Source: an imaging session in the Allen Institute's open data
# What one visual cortex neuron receives when a stimulus repeats, changes or fails to appear

When a stimulus apparently dropped out of a steady visual rhythm, glutamate input to one neuron in mouse visual cortex did not fall silent. Nor did it burst in surprise. It climbed slowly until the next stimulus came, and over the whole cycle the dendrites saw about as much glutamate signal as if the repeated stimulus had been shown. Fourteen of 96 release sites climbed clearly. Those sites also tended to respond strongly to a second rare event, probably a grating that stood still.

Rarity brought no consistent bonus. One rare stimulus delivered its usual input or somewhat more, and another delivered less than usual. The inputs to this cell seem to be governed largely by what they prefer and by what has recently driven them. All of this comes from one neuron in one session, and the identity of each stimulus had to be inferred from the inputs themselves.

## The neuron and the experiment

An excitatory cortical neuron collects thousands of synapses, each releasing glutamate when a spike in its axon succeeds in triggering release. Cells in primary visual cortex often respond less to a repeated stimulus than to a rare one. The repeated pathway may simply weaken, which is called adaptation, or the circuit may actively signal a broken prediction. Watching the synapses shows how much of either is already present in a cell's input.

The neuron lay in the primary visual cortex of an awake, four-month-old male mouse on a running disc. It carried iGluSnFR4f, a fast fluorescent glutamate sensor that can detect single vesicles (Nature Methods, 2025; PMC12904790). A SLAP2 two-photon microscope followed five pieces of spiny dendrite, all logged as belonging to this cell, in two planes for 51 minutes. The cell's layer and its own firing are unknown.

A "site" here is a spot of glutamate release, which may hold one synapse or a few. Responses are percentages of a site's resting fluorescence, measured as the rise above the preceding gap between stimuli unless stated otherwise. That resting "floor" is a running estimate from the troughs of a noisy signal, so differences in level mean more than the levels themselves.

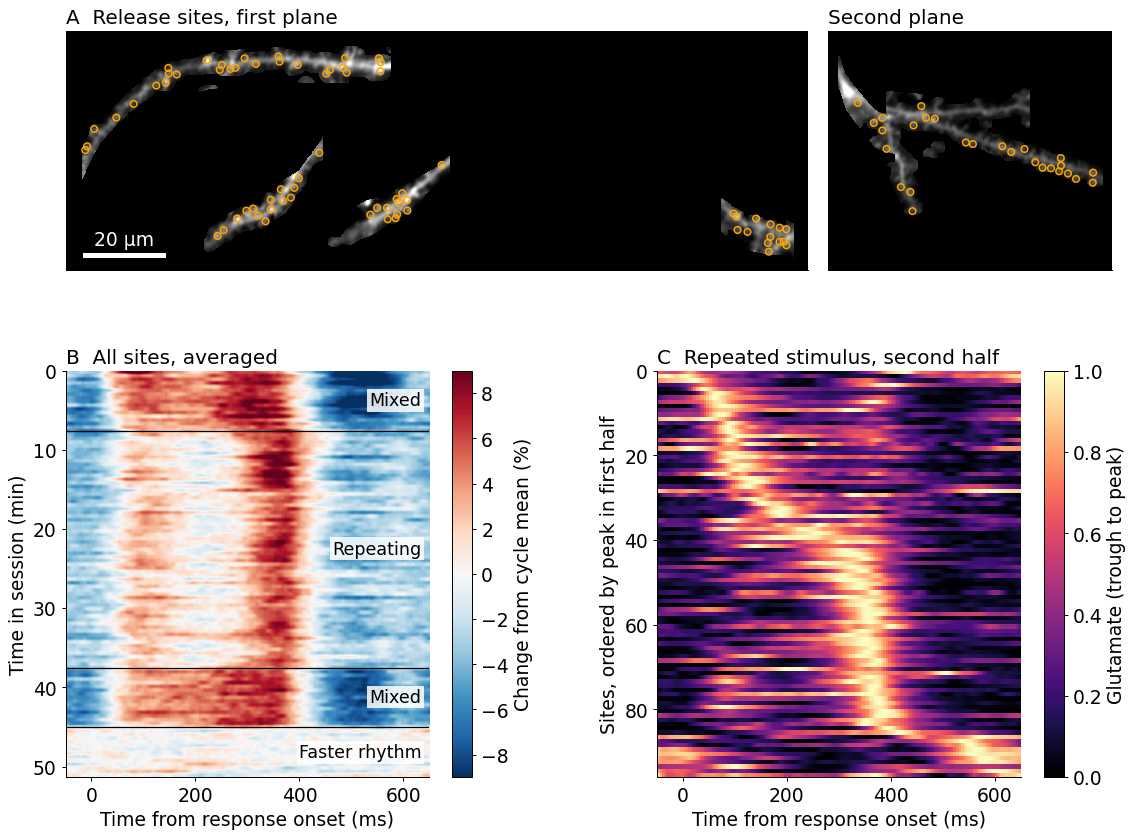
The session was a pilot oddball experiment, in which a common stimulus, the standard, is occasionally replaced by a rare one. The stimulus log and behavioural records were not available with the imaging, but the inputs kept time. For 45 minutes, 95 of the 96 sites (panel A) followed a rhythm of 700 ms, with glutamate raised for about 400 ms of each cycle (panel B). The two planes typically agreed on its timing to within several milliseconds. Time zero throughout is the start of the glutamate response, so the delay from the screen is unknown.

The session opened with 7.5 minutes of varied input patterns in irregular order, which I call a mixed block. Then came 30 minutes in which one pattern filled 94% of 2,452 usable cycles, and then a second mixed block. A weak, faster rhythm at the end was probably receptive-field mapping.

Four rare patterns interrupted the repeating block, 38, 38, 39 and 40 times. Such even counts suggest a programmed schedule. Two matched patterns from the mixed blocks, and I take them to be drifting gratings of other directions. One lacked the onset response, and I take it to be an omission. The last was strong, steady and absent from the mixed blocks, and I take it to be a still grating. Whenever a site's response to a stimulus is given below, that stimulus was recognised from the other four pieces of dendrite.

## Large release events are sparse, and each site has its moment

Large release events were brief and infrequent. A typical one lasted 40 ms at half height and raised a site's fluorescence by about 160%, a size set partly by what stands clear of the noise. The median site produced 0.22 such events per second, with a range of 0.08 to 1.0. In the mixed blocks the average rate was 0.41 per second during responses and 0.17 between them.

A typical presentation drew a large event from only 14 of the 96 sites. Even its best stimulus drew one from the median site on just 28% of presentations, and only 19 sites exceeded one half. These are lower bounds on release, since counting somewhat smaller events doubled the number of active sites. They reflect both whether the axon fired and whether the synapse released.

On average, though, timing was dependable (panel C above). During the standard, 30 sites peaked in the first 150 ms, eight in the next 100 ms, 47 between 250 and 420 ms, and 11 later still. A site's peak typically moved by only 10 to 15 ms between the two halves of the block. The neuron therefore received two waves of excitation from the standard, carried largely by different sites.

The likely cause is that the bars of a drifting grating cross different receptive fields at different moments. In keeping with this, the presumed still grating held nearly the same sites active throughout. Its early and late patterns correlated at 0.81, against 0.37 for the standard, although one of the mixed-block stimuli was nearly as steady at 0.75.

## Selective inputs add up to a weakly selective total

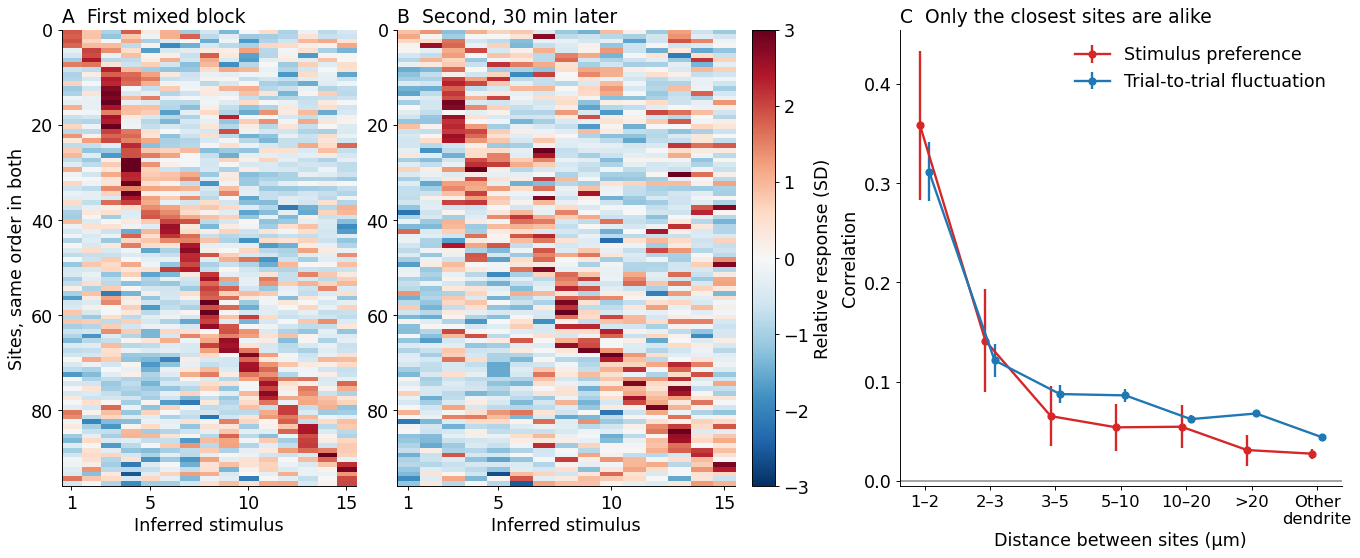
In the mixed blocks the sites fell into 15 recurring patterns. One was nearly twice as common as the rest, so there may have been 16 stimuli. Two separate sets of 54 and 42 sites, each sorted on its own, agreed on the pattern in 67% of single cycles, where chance gave 11%. The two planes agreed in 55%. A few dozen noisy inputs thus carry much of the identity of a single brief stimulus.

Of the 96 sites, 89 distinguished among the patterns. On held-out presentations the median site rose by 22% for its best stimulus and 4% for its worst, against 10% for the average one. Stimulus identity still explained only about 12% of the variation in its signal from one presentation to the next, with imaging noise making up part of the rest.

Favourites differed widely (panel A), and every piece of dendrite hosted between 8 and 11 of them. The average over all sites consequently varied only from 8% to 13.5% across stimuli. Relative to its mean, a typical site's response varied by 57%, and the total by 15%. That remaining bias was about twice what randomly assigned preferences would give. If this neuron fires selectively, its spike threshold, synaptic strengths or inhibition must sharpen a modest bias, assuming these sites are a fair sample.

Preferences largely survived the half hour of repetition (panel B). A site's profile across stimuli correlated at a median of 0.72 between the two mixed blocks, compared with 0.02 between different sites. Interleaved presentations gave 0.88, so some real change occurred. Forty sites kept exactly the same favourite, where noise alone would have left about 48. Shifts in gaze, arousal or focus could account for the change as readily as plasticity.

## Only the closest neighbours are alike

Sites 1 to 2 µm apart had similar preferences, with a mean correlation of 0.36 (panel C above). The resemblance fell to 0.14 at 2 to 3 µm. From 3 to 10 µm it was 0.06, no different from the 0.05 obtained by shuffling positions on the same piece of dendrite. Shared fluctuations from one standard to the next fell off similarly, from 0.31 for the closest pairs to 0.09 at 3 to 10 µm.

These dendrites therefore showed no sign of sorting their inputs into functional stretches. The resemblance below 3 µm could be true clustering, but optical blur, spreading glutamate or one synapse counted twice would also produce it. Other work suggests that neighbouring synapses in mouse visual cortex are grouped by receptive-field overlap, whereas in ferret they are grouped by orientation (discussed in Nature Communications, 2021; PMC8239006). Grouping by receptive field could have gone unseen here.

A few distant sites were tightly coupled. The strongest of 4,403 pairs more than 5 µm apart lay 53 µm from each other, on different limbs of a forked dendrite. When one gave a large event, the other did so within 20 ms on 41% of occasions, against 4% at the same moment of a neighbouring cycle. The coupling held in both halves of the recording. My guess is that one axon contacts the neuron twice.

## Repetition cuts the response by a third to a half

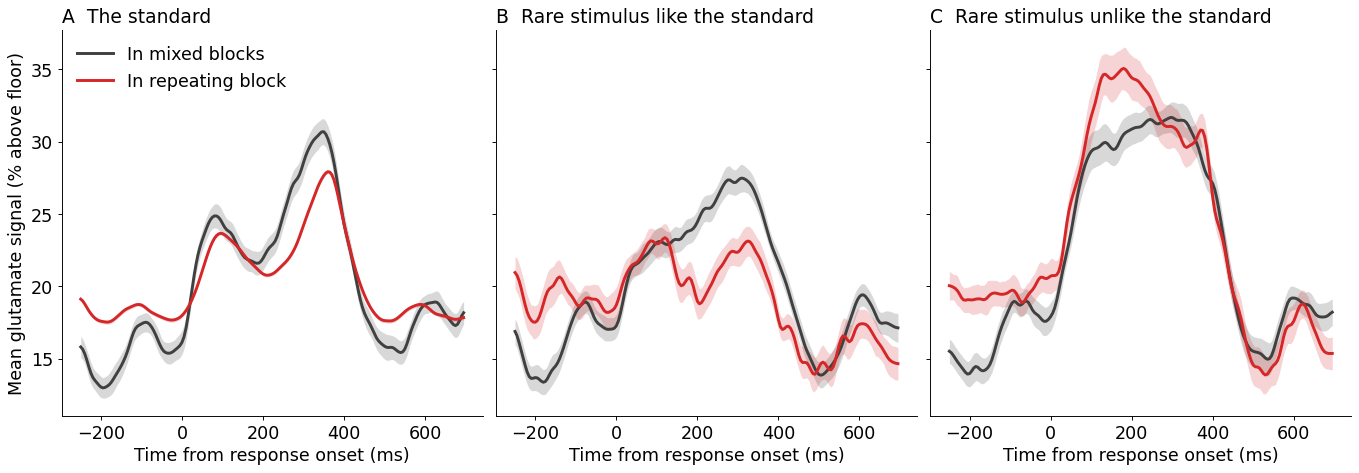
The standard also occurred in the mixed blocks, so the same stimulus can be compared in two settings (panel A; shading shows standard errors). Among varied stimuli it raised glutamate by 9.8%. When repeated, it raised glutamate by 5.1%, or 0.52 times as much (95% interval 0.45 to 0.60). About a quarter of the sites weakened clearly and none strengthened.

The loss was reversible. The response was 8.7% in the first mixed block and 10.9% in the second. It did not deepen steadily either, staying between 4.0% and 6.3% in every tenth of the repeating block.

Part of the halving came from a different starting point. The signal during the response fell only from 25.1% to 23.2% above the floor, while the signal in the preceding gap rose from 15.3% to 18.1%. Much of that rise reflects which stimulus came before. In the mixed blocks the gap sank to 15.8% after the other stimuli but only to 17.3% after the standard, not clearly below the level between repeated standards. Measured against the following gap, which comes after the same stimulus in both settings, the response kept 0.64 of its size. Repetition itself thus removed about a third.

Because the sensor reports glutamate, the change lies in what the axons deliver, through less firing or less release. The deeper gaps after other stimuli could come from inhibition that briefly quiets the presynaptic cells. Inhibition was not measured, so this is a hypothesis.

## A rare stimulus does not guarantee extra input

The two rare gratings fared very differently. One normally drove a set of sites unlike the standard's, with a correlation across sites of 0.14. As an oddball it raised glutamate by 11.8%, more than twice the repeated standard's response. Yet it had already produced 12.8% in the mixed blocks, where it broke no pattern (panel C above). The ratio was 0.93, with an interval of 0.77 to 1.11. One site was clearly enhanced and four were reduced.

That comparison works against the oddball, which starts from the shallow gap a standard leaves. Early in the response it reached 35% above the floor, against 30% in the mixed blocks. Measured against the following gap it was 1.2 to 1.4 times its mixed-block size, with eight sites clearly enhanced and none reduced. A modest bonus for surprise is therefore quite possible, although escaping the adaptation caused by similar gratings in the mixed blocks would look the same. Most of its advantage over the standard needs no such bonus.

The other rare grating shared more sites with the standard, with a correlation of 0.50. It was equally rare, but its response fell from 8.3% in the mixed blocks to 2.4% as an oddball (panel B). More than a dozen sites weakened and none strengthened. The same shallow gap inflates this loss: against the following gap the response kept about three quarters of its size, with an interval that included no change.

Adaptation that spreads to similar stimuli is the simplest account of both results. It may be incomplete, because the sites most driven by the standard were only somewhat more likely to lose their response to the similar grating (rank correlation 0.21, or 0.32 against the following gap). Suppression within the wider network may contribute. A recent preprint on spiking in mouse visual cortex found no average excess for oddballs over a control, although population patterns did differ (bioRxiv, 2026; PMC13648692).

## During an omission, a minority of inputs climb

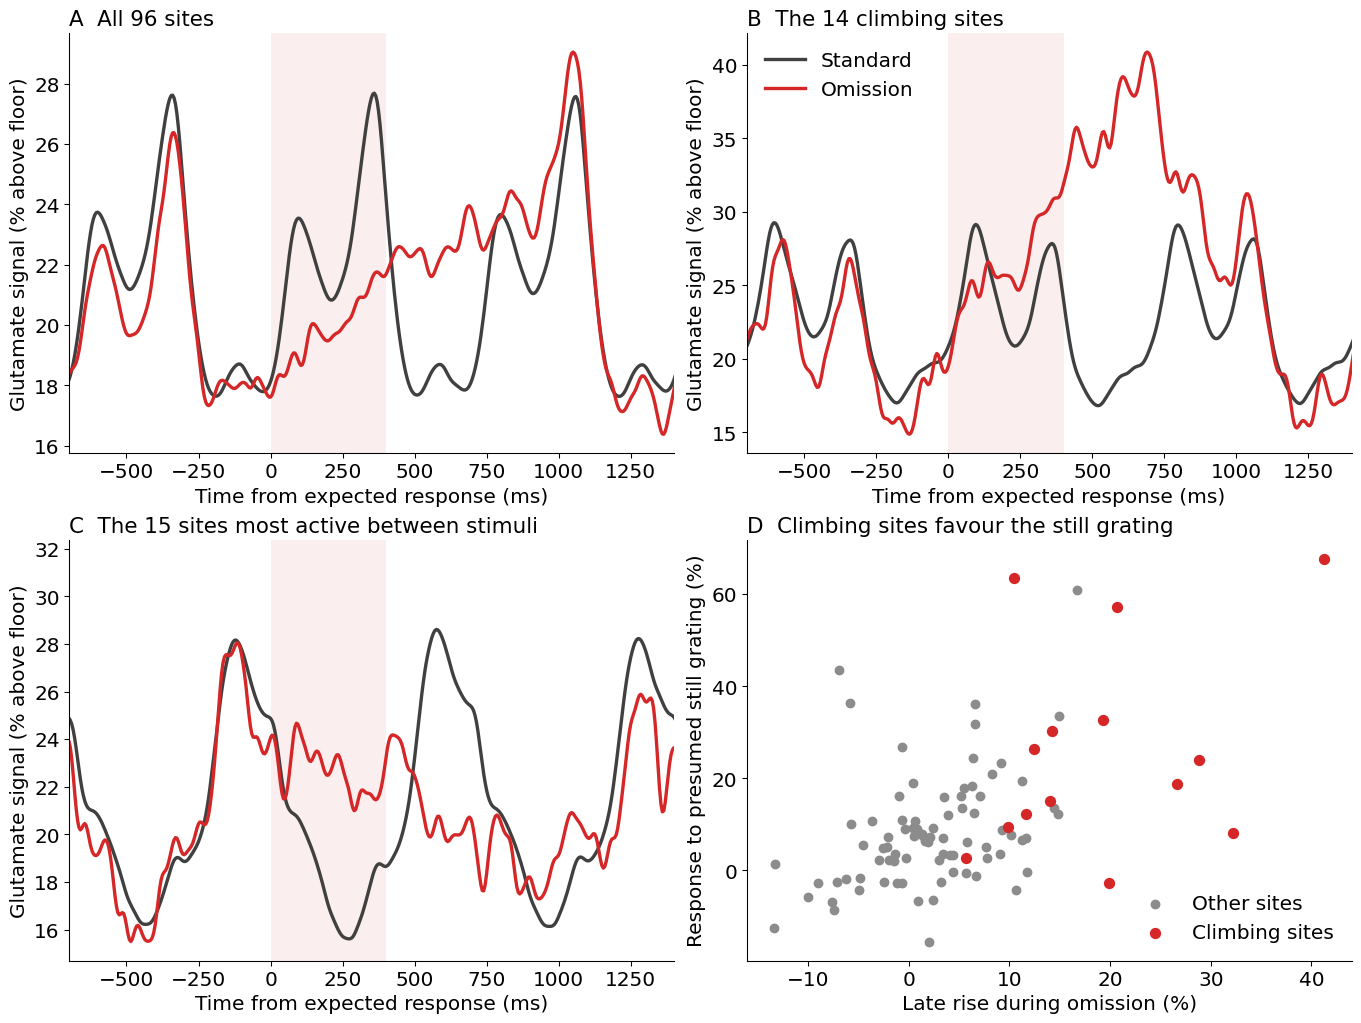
On the 39 presumed omissions, the inputs showed no clear burst when the stimulus was due (panel A; the shaded band marks the missing response). Omissions were recognised partly by this absence, but they were as numerous as the other rare events, so few can have been missed. Early in the cycle the inputs rose by 1.0%, indistinguishable from zero, where a standard gave 4.2%. They then kept rising. Between 400 and 700 ms they stood 4.6% above the preceding gap, when after a standard they had returned to 0.6%. Over the whole cycle, the signal averaged 21.1% above the floor without a stimulus and 21.2% with a standard.

Fourteen sites climbed clearly, where about one would be expected by chance (panel B). They were scattered over all five pieces of dendrite. Their late rise averaged 19%, about three times their response to the standard itself. Sites chosen on half of the omissions rose by 18% on the other half, and the group rose on 36 of the 39 occasions. The climb ended when the next stimulus arrived.

These were not the sites that normally fill the gaps. Fifteen sites were more active between standards than during them, and none of those was a climber. During an omission their signal sagged, and their usual peak in the gap never came (panel C). They appear to need a stimulus to end, as inputs driven by stimulus offset would.

The climb seems to begin in the ordinary gap, before anything has gone wrong, and then simply continues. That argues against a signal triggered by detecting the omission. Similar uninterrupted ramps occur in the spiking of visual cortical neurons in mice performing a task with omitted images (Science Advances, 2025; PMC12094227). VIP inhibitory neurons also ramp between familiar images, although the same study found such ramping rare in excitatory cells (eLife, 2020; PMC7043888). Here a ramp is present in the excitatory input to a single cell. Gradual recovery from suppression and growing anticipation would both produce it, and a fixed rhythm cannot separate them.

## The climbing inputs also favour the presumed still grating

The presumed still grating raised glutamate by 26% at the 14 climbing sites and by 8% at the others. Across all sites, the omission climb and the still-grating response had a rank correlation of 0.48 (panel D above). It remained 0.45 after allowing for each site's general responsiveness and variability. The overlap was partial, since some strong climbers hardly responded to the still grating.

The climbers were not simply better synapses or general detectors of novelty. In the mixed blocks they responded like the rest, at 10.8% against 10.6%, and 13 of the 14 had stimulus preferences. For the rare grating unlike the standard they gave 13% against 12%.

What an omission and a still grating share is the absence of motion. My guess is that these axons come from cells that prefer slow or steady images and are held back by each drifting stimulus. They could instead report that expected motion is missing. The still grating was not detected outside the repeating block, so this session cannot decide between the two. Showing it where it breaks no pattern would be the test.

## What else could explain these results

Movement of the tissue is an unlikely source of the responses. Sideways displacement locked to the rhythm was under 0.02 µm, and omissions brought no extra movement. Bouts of brain motion, the only available hint of running or fidgeting, did matter a little. They raised the signal between standards from 17.6% to 19.4% and trimmed the response from 5.3% to 4.4%. With those bouts excluded, the loss with repetition was unchanged and the climbing sites still rose by 20%. Changes in arousal or gaze without body movement remain untested.

Resting fluorescence faded by 44% over the session. Fading cannot explain a response that recovered in the second mixed block, or differences between interleaved stimuli. Stray light from the screen would not give neighbouring sites different preferences and different peak times. Glutamate drifting in from synapses on other cells could not be separated out, and may add to any site's signal.

The main uncertainty is the naming of the stimuli. The rare patterns themselves are robust, since 93% to 97% of them were recognised again when any one piece of dendrite was left out. Calling them an omission, a still grating and two drifting gratings is an interpretation. The sites are also the more active and visible of this neuron's thousands of inputs, so quieter synapses may behave differently.

